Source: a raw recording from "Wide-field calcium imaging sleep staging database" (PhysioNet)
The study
The collection holds GCaMP recordings of 12 mice at 16.81 Hz, scored by the authors in 10 s epochs as wake, NREM, REM or artefact, as a database for sleep staging.

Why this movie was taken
It is one minute of one recording among many, picked to contain a change of scored state if there was one, not for what it shows; it may be uneventful. The authors' scores for the six 10 s epochs are awake, awake, awake, NREM, NREM, NREM; a score covers a whole epoch, so it does not time a transition exactly. No stimulus is stated. One panel shows live widefield GCaMP fluorescence (calcium) over the whole dorsal cortex, front apparently up; single cells are not resolved. Mid-grey is baseline, white +2.8%, black -2.8%; outside the brain is also black. The whole-brain mean appears to have been removed, so shared slow waves are hidden and regions can look opposed. The movie has 504 frames over 0 to 60 s (about 0.12 s each), each the mean of 2, enlarged 4-fold. Contrast is fixed throughout. Spatial scale not recorded.

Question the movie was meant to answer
Does the spatial pattern or timing of cortical calcium signals differ between epochs scored awake and NREM, and if so, where and how?

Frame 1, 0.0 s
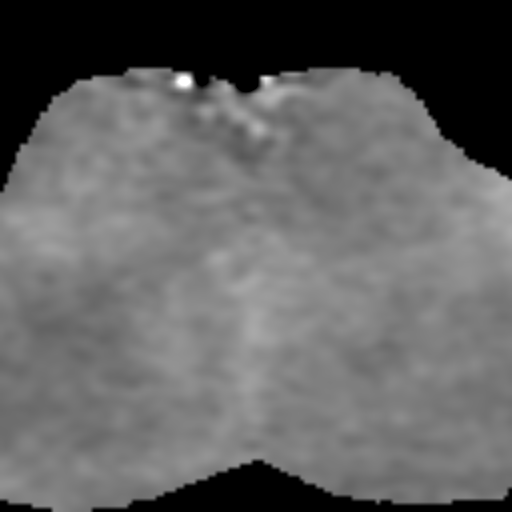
The dorsal cortex of both hemispheres is near baseline and only weakly patterned in this epoch scored awake. Frontal and motor areas lie toward the front, somatosensory cortex laterally, retrosplenial cortex along the posterior midline, and visual areas behind and to the sides. GCaMP brightens when calcium enters active cells, so each point reports pooled activity of many cell bodies and their processes, probably mostly neurons.

From other work, acetylcholine and noradrenaline keep the waking cortex depolarised and desynchronised, with local activity following movement, whisking and sensation. As this drive falls in NREM, thalamocortical networks alternate between firing and silence, producing slow waves that often travel. The recording asks whether regional calcium patterns change as this mouse passes from wake-scored to NREM-scored epochs.

Here lateral cortex, probably somatosensory, sits slightly above the whole-brain mean on both sides, and so does the posterior midline, while territory behind the lateral band, clearest in one hemisphere, sits slightly below. With the mean removed, "below" need not mean inhibited, and a shared rise would be invisible. The sharp bright and dark spots at the frontal midline more likely reflect vessels, blood flow or slight brain motion than local firing. One frame cannot establish brain state.

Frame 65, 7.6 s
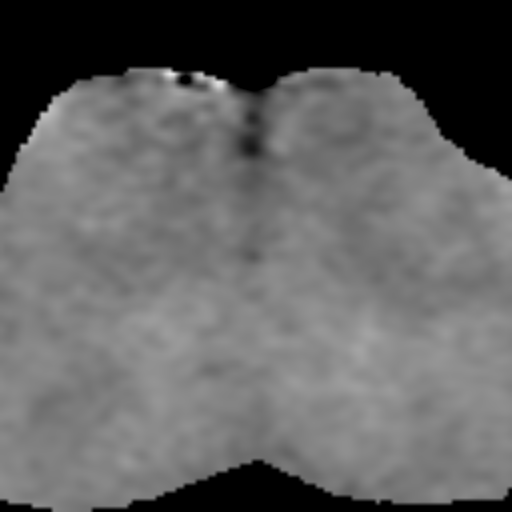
The waking cortex stays mostly weakly patterned, with small, shifting regional calcium differences, as expected if local circuits are active without one dominating. The slight lateral elevation, probably somatosensory, fades over the first few seconds, and faint low patches lie in roughly matching places in both hemispheres near 6 s.

One medial frontal area, probably secondary motor cortex, lies below the whole-brain mean in one hemisphere, on and off from about 2.4 s. Around 6.7–7.4 s it deepens, the opposite side dips too, and medial and posterior cortex rises, more on the side of the deeper frontal low. This brief contrast is clearly larger than the usual variation, so it is probably a real shift of activity from front to back, perhaps with a change in attention or movement, although mean removal can make a posterior rise lower the front.

A narrow dark line along the expected course of the superior sagittal sinus appears within the first second, reaches about 1.2–1.3% below baseline by 3–4 s and stays dark to 7.6 s, flickering from frame to frame. More haemoglobin absorbing light, or slight brain movement, explains it better than silenced neurons. Nothing yet indicates sleep.

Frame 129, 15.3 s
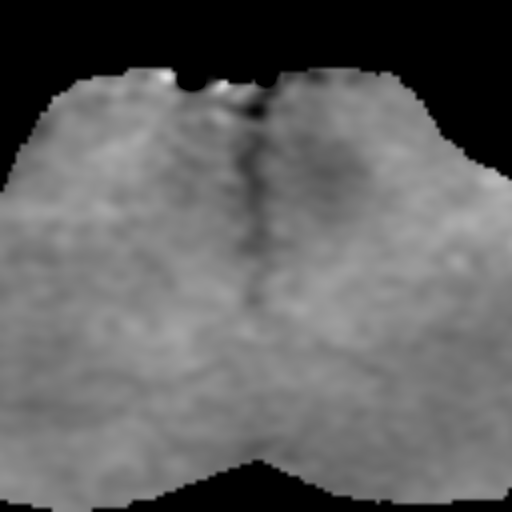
Medial frontal cortex, probably secondary motor cortex, stays below the whole-brain mean in one hemisphere while the mouse is still scored awake. The low, already present before this interval, is there throughout, averaging about 0.4% below the mean, with a changing outline that is compact and clear at 15.3 s. Its counterpart across the midline is much weaker. Such persistence makes flicker unlikely. Its neurons may be firing less than elsewhere, perhaps because motor drive is low during quiet waking, but the same contrast would arise if the rest of cortex were raised. Slow blood-volume change is another candidate, since haemoglobin absorbs GCaMP light.

Medial cortex further back is slightly raised around 10.1 s, then evens out; the weak lateral and posterior lows come and go.

The sinus line is weakest around 8.7 s, returns patchily, and reaches further back by 15.3 s, so this vascular or motion signal recurs rather than simply fading. No sustained pattern points to sleep.

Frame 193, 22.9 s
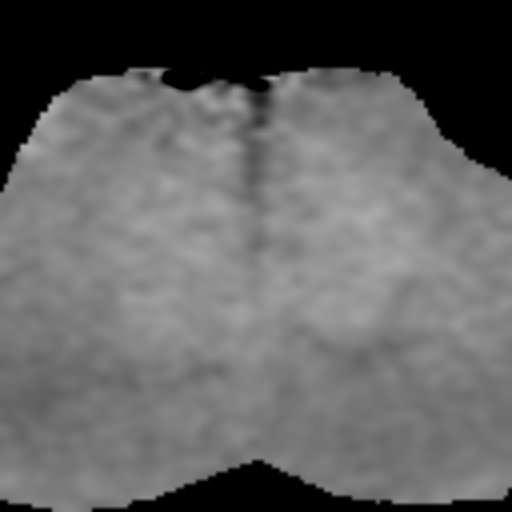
Medial sensorimotor cortex fires a brief burst in both hemispheres at 19.3 s, the strongest event so far, while the mouse is scored awake. It rises over about 0.2 s to roughly 1.1% above the mean in one hemisphere and half that in the other, and fades by about 19.9 s. The place, probably limb or trunk somatosensory cortex and adjoining motor cortex, suits feedback from a small movement or twitch, but no movement signal is available. A local volley through shared thalamic or callosal input is the alternative. A weaker, evenly matched rise follows at 22.4 s.

The one-sided medial frontal low wanes gradually rather than ending at once: it is absent at 16.6 s, returns weakly and diffusely at 17.8 and 20.4 s, and by 22.9 s the same territory is slightly above the mean. At 22.9 s motor and adjoining somatosensory cortex is marginally raised on both sides and posterior cortex marginally lowered, though mean removal can create such opposition.

The sinus line fades, then darkens at 19.1 and 21.6 s, consistent with vascular pulsation, breathing or brain motion. No clear sleep pattern has emerged.

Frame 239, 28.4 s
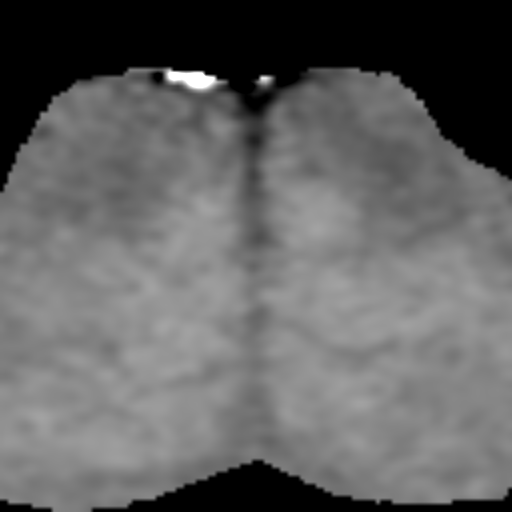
Visual cortex in both hemispheres joins in a brief, strong rise while the mouse is still scored awake, the clearest posterior event so far. Until 26.6 s, the raised motor-somatosensory and lowered posterior pattern largely persists, so it was more than a single-frame fluctuation; one hemisphere's probable somatosensory cortex brightens focally at 23.6–24.3 s, fades by 24.9 s and brightens again near the same place at 25.2–25.6 s, so the same local circuit was probably engaged twice. At 27.4 s the posterior, probably visual, areas are well above the mean, with a low band just in front. By 28.4 s that contrast has mostly dispersed, central and posterior cortex is broadly raised, and anterolateral cortex is low on both sides.

The speed and symmetry suggest pooled calcium activity driven through shared thalamic or callosal input. It could be a waking response to light, eye movement or arousal, or an early drowsy slow wave; low-then-high posterior cortex does not prove travel, because mean removal can create opposing lows. The sinus line darkens along most of the midline by 28.4 s, so blood-volume change or motion may contribute.

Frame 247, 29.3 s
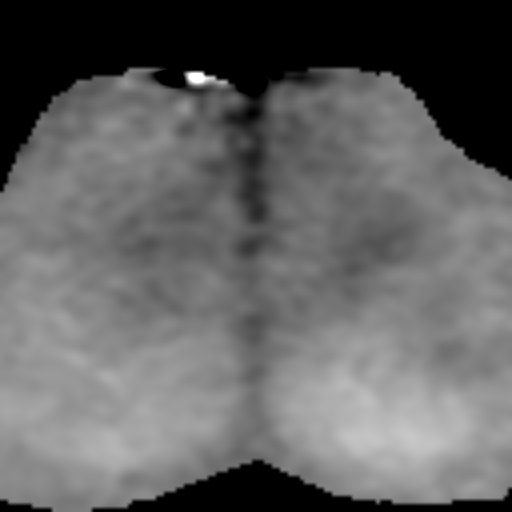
Visual cortex on both sides rises again about 2 s after its first burst, more strongly in one hemisphere, while sensorimotor cortex falls below the mean. The medial motor rise fades by 28.9 s, and one hemisphere's posterolateral low at 28.7 s is brief. Posterior cortex brightens from 29.0 s, paired sensorimotor lows become distinct at 29.2 s, and by 29.3 s visual cortex dominates.

Shared thalamic or callosal drive probably recruits both visual areas, with unequal local responses. A repeat so soon, just before the first NREM-scored epoch, makes a drowsy slow wave more plausible, but waking visual or arousal-related activity remains possible. The low shifts from anterolateral toward central cortex, perhaps a travelling phase of reduced firing, although mean removal could produce such opposition.

The sinus line weakens, then darkens sharply between 29.2 and 29.3 s. That is too abrupt for a slow blood-volume response and favours pulsation or brain motion.

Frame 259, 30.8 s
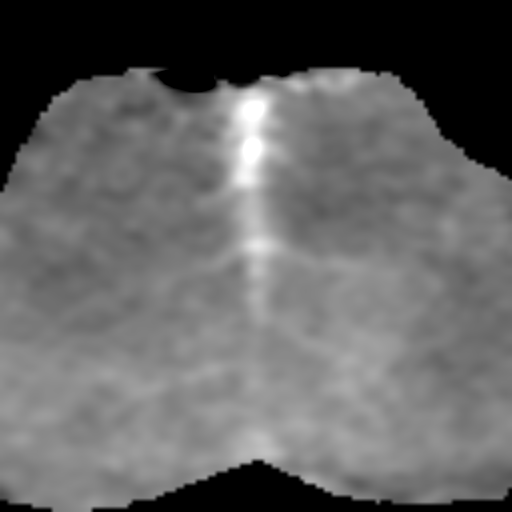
Visual cortex winds down from its burst within about 0.3 s. A weaker rise outlasts it in posterior cortex, with a patch in one hemisphere, probably parietal or anterior visual cortex, lasting to 30.5 s. The paired sensorimotor lows hold their place until about 30.2 s, now within the first NREM-scored epoch. Then the low moves gradually forward on both sides: sensorimotor cortex recovers while medial frontal cortex becomes the lowest region by 30.8 s. This sequence would fit the quiet phase of a slow wave spreading forward. Waves running from visual to motor cortex are described in lightly anaesthetised mice [PMC5401891], but frontal calcium falling in place while other regions recover would look similar, and one pass cannot prove travel.

The superior sagittal sinus reverses from dark to strongly bright, stepwise from 29.8 s, and by 30.8 s its side branches, probably cortical veins, brighten too. A shared fall in cortical calcium could leave vessels looking bright after mean removal, but that should lift the whole sinus about equally, whereas it changes by over 3% at the front and only about 1% at the back. Most of the reversal is therefore probably local, from less blood or brain movement, and a shared trough is not established.

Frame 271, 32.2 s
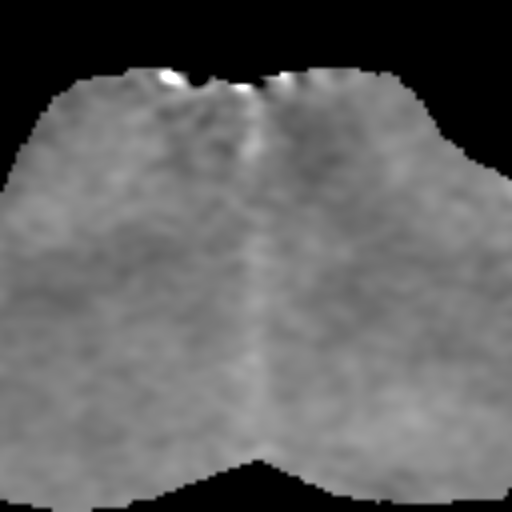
Frontal cortex leaves its low phase gradually and the cortex returns to a weakly patterned state within the first NREM-scored epoch. The front-low, posterior-high contrast relaxes over about half a second, with posterior cortex staying slightly raised to about 31.3 s, which would fit frontal neurons resuming firing after a quiet phase. Medial frontal, probably secondary motor, cortex then stays low, mainly in one hemisphere, through 32.2 s. This resembles the lasting one-sided low of wake-scored time, so it does not mark sleep. By 32.2 s anterolateral cortex is faintly raised on both sides, with a weak low band behind it, but no new large event has followed.

The superior sagittal sinus loses about two-thirds of its peak brightness by 31.3 s and brightens again at 31.4 s. It then stays raised to 32.0 s before reaching baseline, while its side veins fade and a thin posterior midline trace remains. A return of blood over one to two seconds, or settling of the brain after a movement, could do this; recovery of a hidden shared calcium signal is possible but not shown.

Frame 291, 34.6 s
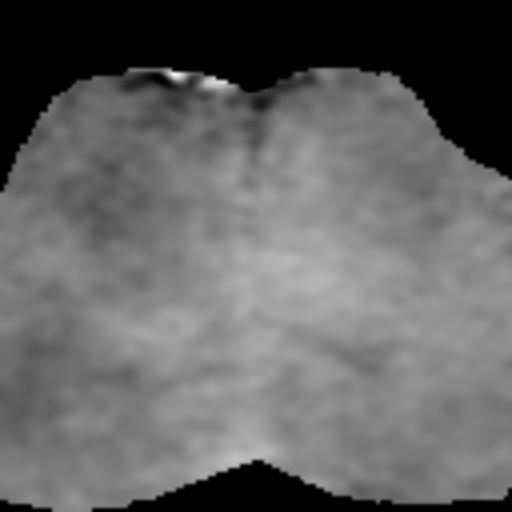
Motor cortex in one hemisphere, joined by medial cortex back to the retrosplenial midline, becomes relatively more active late in this NREM-scored interval, while anterolateral cortex opposite falls below the mean. First, a weak central rise appears at 32.6 s and the one-sided medial frontal low fades by about 33.4 s. The same motor territory then rises above the mean at 33.9–34.0 s and again at 34.4–34.5 s, by about 0.7%, with little change across the midline. By 34.6 s the rise is centred on medial sensorimotor cortex and anterolateral cortex is low on both sides, far more in the other hemisphere.

This is the most asymmetric episode so far, so it looks like local recruitment within one hemisphere rather than a bilateral slow wave driven by shared input. No travelling front is clear, and focal sensorimotor events also occurred during wake-scored epochs.

The frontal sinus darkens from 33.0 s, and thin oblique lines, probably veins, darken by 34.6 s. The darkening is uneven along the midline, so blood volume or motion explains it better than a hidden shared calcium rise.

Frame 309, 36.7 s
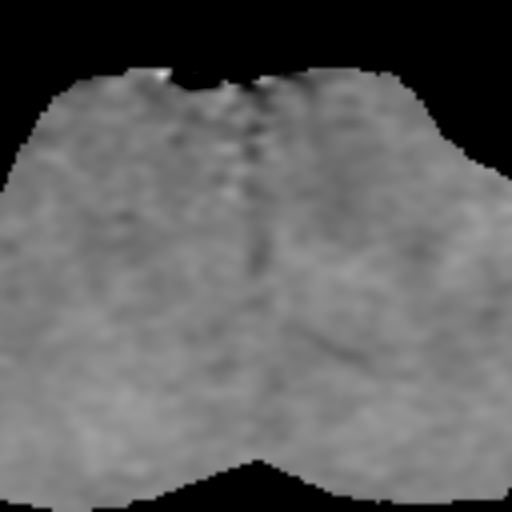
Frontal cortex passes through a second, weaker low phase, now well inside NREM-scored time. The medial rise fades by 35.0 s as lows gather in sensorimotor cortex on both sides, deeper in one. By 35.3 s they spread across frontal cortex, leaving posterior cortex relatively higher, and this contrast softens from 36.0 s. By 36.7 s only a slight posterior elevation remains, with a faint frontal low in one hemisphere. A quiet phase of frontal circuits would fit, though mean removal lets a posterior rise look the same.

The superior sagittal sinus brightens from 35.3 s, peaks at 36.0 s along with a curved side vein, and is patchily dark again by 36.7 s. The oblique posterior vein also loses its darkness around 36.0 s, then regains it. Separate vessels changing together, after a frontal low as at 29.8–30.8 s, could reflect a shared dip in calcium, but again the front of the sinus changes far more than the back, which favours blood volume or motion. The two bright peaks lie about 5 s apart, slower than the individual slow waves of NREM and closer to a vascular or arousal rhythm.

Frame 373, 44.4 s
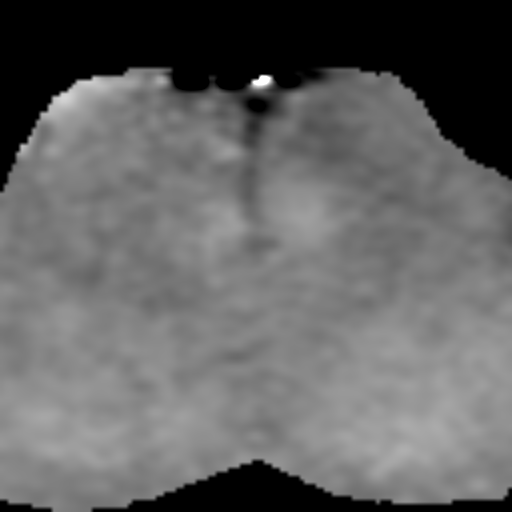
The cortex enters a strong, bilaterally matched contrast well inside NREM-scored time. It builds from 38.5 s, peaks at 39.0–39.5 s and dissolves by about 40.3 s: central and posterior areas, probably somatosensory, parietal and visual, rise above the mean while frontal and anterolateral cortex falls below. Shared thalamic or callosal input probably coordinates the sides, but it lasts over a second and resembles the wake-scored map at 28.4 s, so it does not mark NREM. The sinus flips between bright and dark several times in half a second while the cortical pattern holds. That is too fast for a hidden calcium rise and suggests movement or pulsation; a small twitch may accompany the event.

A lasting sinus brightening follows at 40.8–41.8 s with a low in one medial frontal area, about 5 s after the last.

More local activity then emerges. A compact visual focus in one hemisphere pulses at 41.4, 42.0 and 43.1 s with almost no partner opposite. Paired medial motor patches appear at 41.7–41.9 s and return at 43.5–43.9 s, stronger on one side; by 44.4 s both posterior cortices are modestly raised.

One anterolateral margin is bright on and off from 39.2 s, as it was briefly in wake-scored time, so a motion or edge effect is likely.

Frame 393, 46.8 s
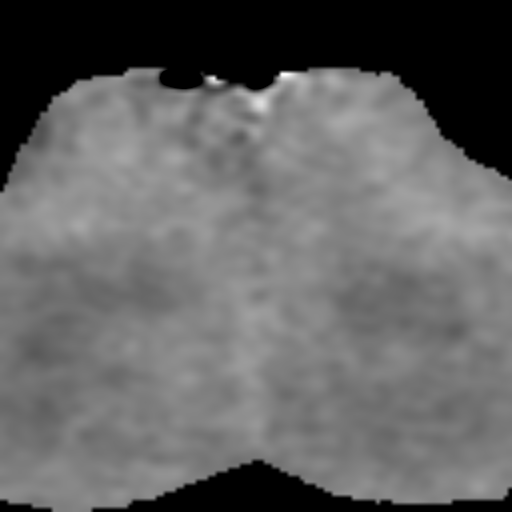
The cortex moves through three short-lived patterns, still within NREM-scored time: a matched posterior rise, a focal motor burst, and a front-high, back-low map. The one-sided medial motor rise weakens by 44.7 s. At 44.9–45.0 s posterior cortex rises on both sides while frontal cortex and the sinus darken, over in about 0.2 s. Anterolateral cortex lifts by 45.3 s and the map is nearly even at 45.9 s. At 46.2–46.3 s medial motor cortex bursts focally in one hemisphere, near the earlier patch, with only a faint partner, so a local circuit is probably re-engaged.

By 46.4 s paired lows lie in anterolateral and frontal cortex. By 46.8 s those areas are above the mean, and the lows lie further back, in probable posterior somatosensory and parietal cortex. A quiet phase passing backward is conceivable, but the exchange takes only one or two frames with no intermediate position, so two separate local changes, sharpened by mean removal, are more likely.

The sinus loses most of its darkness without clear brightening. The bright anterolateral margin vanishes by 45.6 s and then darkens, still favouring motion or an edge effect.

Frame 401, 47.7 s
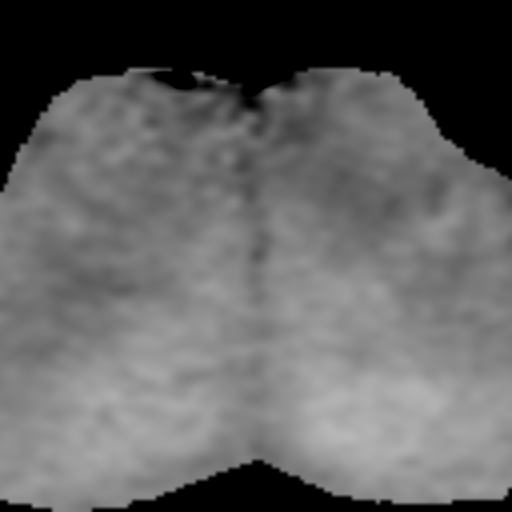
Visual cortex in both hemispheres switches on abruptly within NREM-scored time, ending a phase led by anterolateral cortex. Anterolateral cortex, probably including motor and anterior somatosensory areas, strengthens on both sides from 46.9 to 47.4 s. Posterior cortex stays level or low, with a weak visual low in one hemisphere. By 47.6 s the map has reversed: visual cortex is high, first more strongly in one hemisphere and better matched by 47.7 s, while frontal and lateral cortex is low, unevenly between sides.

This order fits a slow wave's active phase reaching frontal circuits before visual ones, but no intermediate front crosses the cortex, so separate activations are equally plausible. The frontal drop within one or two frames is probably partly mean removal, as a large posterior rise pulls the rest down; GCaMP usually decays more slowly. The paired parietal lows barely moved before the reversal, weakening my suggestion of a backward-passing quiet phase. Similar visual bursts occurred at 27.4 and 29.3 s, so this pattern is not specific to NREM.

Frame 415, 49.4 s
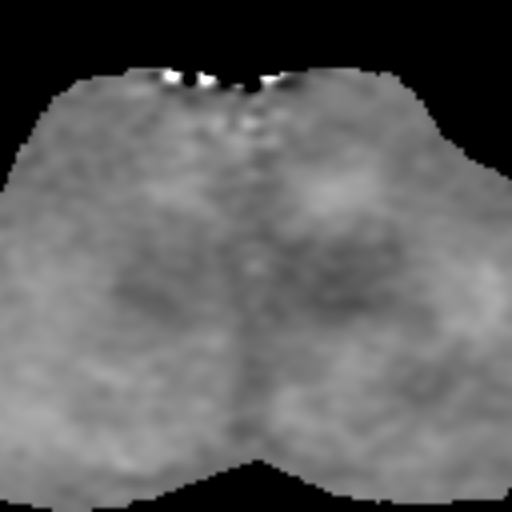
Visual cortex fires a second bilateral burst, then activity gives way to a more local pattern led by motor cortex, all within NREM-scored time. The visual rise largely collapses by 48.0 s, returns from 48.1 s, peaks at 48.2 s, stronger in one hemisphere and with frontal cortex low again, and is nearly gone by 48.5 s. Two bursts about 0.5–0.6 s apart would fit delta-range slow waves, but one repeat does not establish a rhythm.

Medial motor cortex then activates more gradually: a faint patch shows in one hemisphere at 48.7 s, fades, grows again from 49.1 s and is joined by a weaker partner at 49.4 s, a few tenths of a second later. Callosal or shared thalamic input probably recruits the second side. Paired lows deepen just behind, probably in medial somatosensory and parietal cortex, while lateral somatosensory cortex is raised. Subtracting one mean would shift all regions alike, so these compact lows probably mark neurons relatively quieter than their neighbours, though local blood volume could contribute. Visual cortex fades before motor cortex rises, without a visible front crossing between them, so a travelling wave remains unproven.

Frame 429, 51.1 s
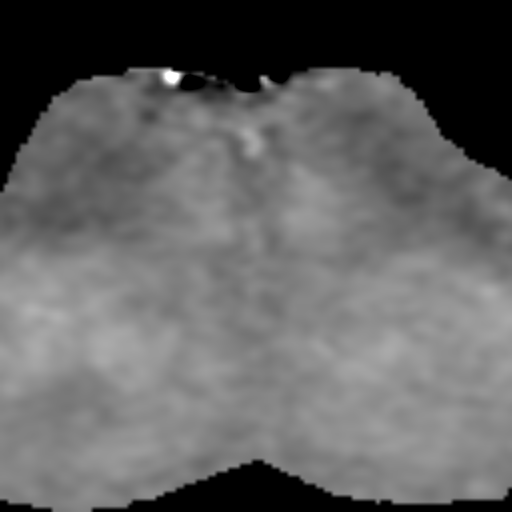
Motor cortex fires a run of local bursts, and the cortex then shifts to a broad pattern with central and posterior areas high and anterolateral areas low, matched across hemispheres and still within NREM-scored time. The medial motor patches are strongest at 49.5–49.9 s, vanish by 50.1 s, return at 50.3 s, dip at 50.5 s and return again at 50.7–50.8 s. Each time they lie in the same place, with a weaker partner across the midline, so one linked motor circuit is probably re-engaged. Gaps of about 0.4–0.6 s suit delta-range slow waves confined to motor cortex. By 51.1 s the patch is weaker and better matched across the midline.

The paired medial somatosensory-parietal lows persist to 50.5 s beside raised lateral somatosensory cortex, supporting locally quieter neurons over mean removal alone. They fill in by 50.8 s as anterolateral cortex drops, with no resolved front.

The sinus is bright on and off from 49.6 to 50.6 s, while motor cortex is active, so its brightening does not require a frontal trough; blood volume or motion is more likely. The final map resembles 39.2 s and wake-scored 28.4 s, so it recurs across states.

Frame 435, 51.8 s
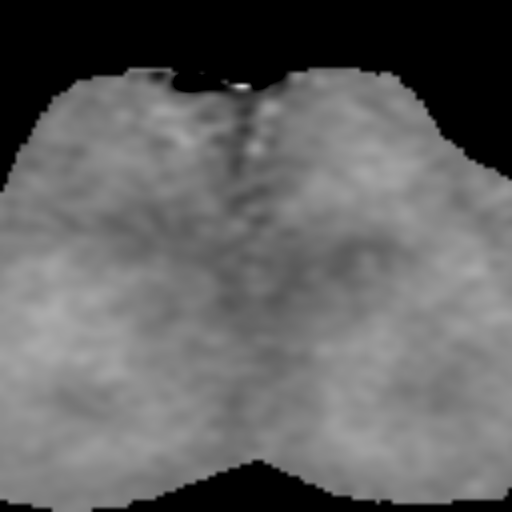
Motor cortex fires another local burst and activity then becomes broader across frontal cortex, still within NREM-scored time. The anterolateral lows persist at 51.2 s and ease from 51.3 s. By 51.4 s a compact medial motor patch stands out in one hemisphere, alongside raised lateral somatosensory cortex on both sides and paired lows in probable medial somatosensory-parietal and visual cortex. The patch is softer at 51.5 s and diffuse by 51.7 s. At 51.8 s adjoining frontal cortex is raised more widely, more strongly in that hemisphere, perhaps as local connections recruit neighbours, though relief of a quiet phase would look similar.

The burst comes about 0.7 s after the last and in the same place. With those near 49.7, 50.3 and 50.7 s it makes a run of four, spaced irregularly at about 0.4–0.7 s, which fits delta-range waking and silencing of one motor circuit better than isolated events. The medial lows return and persist as a central low band, so their filling-in at 50.8 s was only transient. The frontal sinus darkens abruptly at 51.8 s, which favours motion or pulsation.

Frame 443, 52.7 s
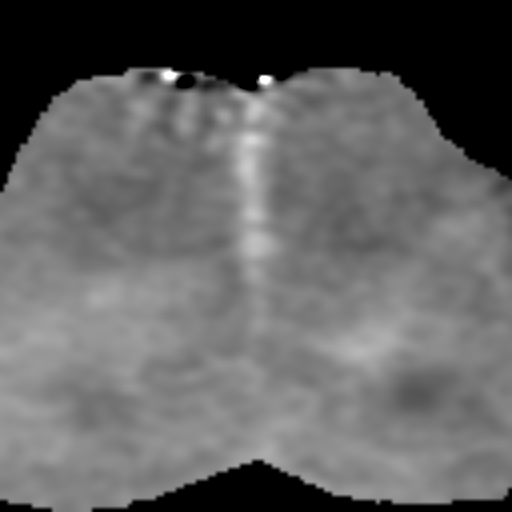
The central low, in probable medial motor-somatosensory cortex, deepens on both sides and then moves forward through frontal cortex, within NREM-scored time. It is deepest at 52.0–52.1 s while frontal cortex ahead is still raised, more so in one hemisphere. From 52.2 s the frontal rise fades while somatosensory and parietal cortex behind recovers, and by 52.7 s a diffuse low covers frontal cortex on both sides, leaving posterior cortex modestly higher. This takes about half a second, as near 30.2–30.8 s, and fits a quiet phase of a slow wave spreading forward, though frontal calcium decaying in place while cortex behind recovers would look similar.

The superior sagittal sinus brightens from about 52.4 s, as near 30, 36 and 41 s. The increase is again largest at the front, and the sinus also brightened near 50 s while motor cortex was active, so the pairing with frontal lows is loose and does not reveal a hidden shared trough. The frontal sinus darkness at 51.8 s was mostly gone by 51.9 s, so pulsation or motion explains that better.

Visual cortex in one hemisphere keeps a compact low beside a raised, probably parietal, patch from about 52.1 s, with a fainter counterpart opposite, suggesting that local differences persist.

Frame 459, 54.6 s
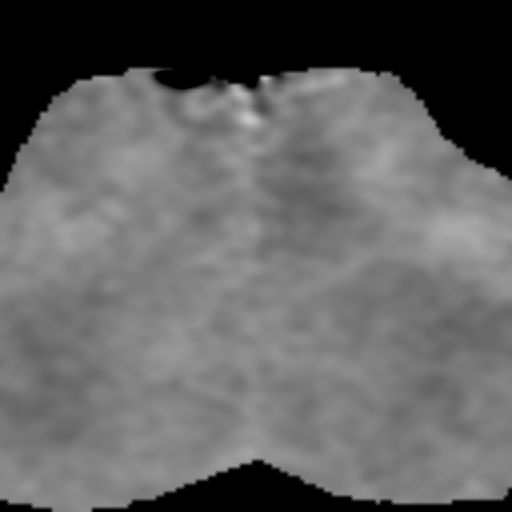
The cortex emerges from the frontal low and returns to a weak, local pattern within NREM-scored time. The most anterior cortex recovers by 53.1 s, but medial frontal and sensorimotor cortex dips again at 53.2–53.4 s, so recovery comes in steps and the quiet phase may repeat locally. Lateral, probably somatosensory, cortex rises focally in one hemisphere at 53.1 s and stays raised, with a clearer partner by 54.3–54.6 s, perhaps through callosal or shared thalamic drive. The visual low widens and becomes bilateral by 53.7 s, then disperses by 54.3 s. Medial frontal cortex dips on both sides at 54.3 s but stays low mainly in one, resembling wake-scored lows.

The superior sagittal sinus is brightest at 53.3–53.7 s, extends along the posterior midline, then fades through 54.0 s and is nearly gone by 54.3 s. It therefore peaks more than half a second after the first broad frontal low and outlasts it. That lag would suit a vascular response, such as a fall in blood volume, better than an instantaneous mirror of cortical calcium, though motion remains possible.

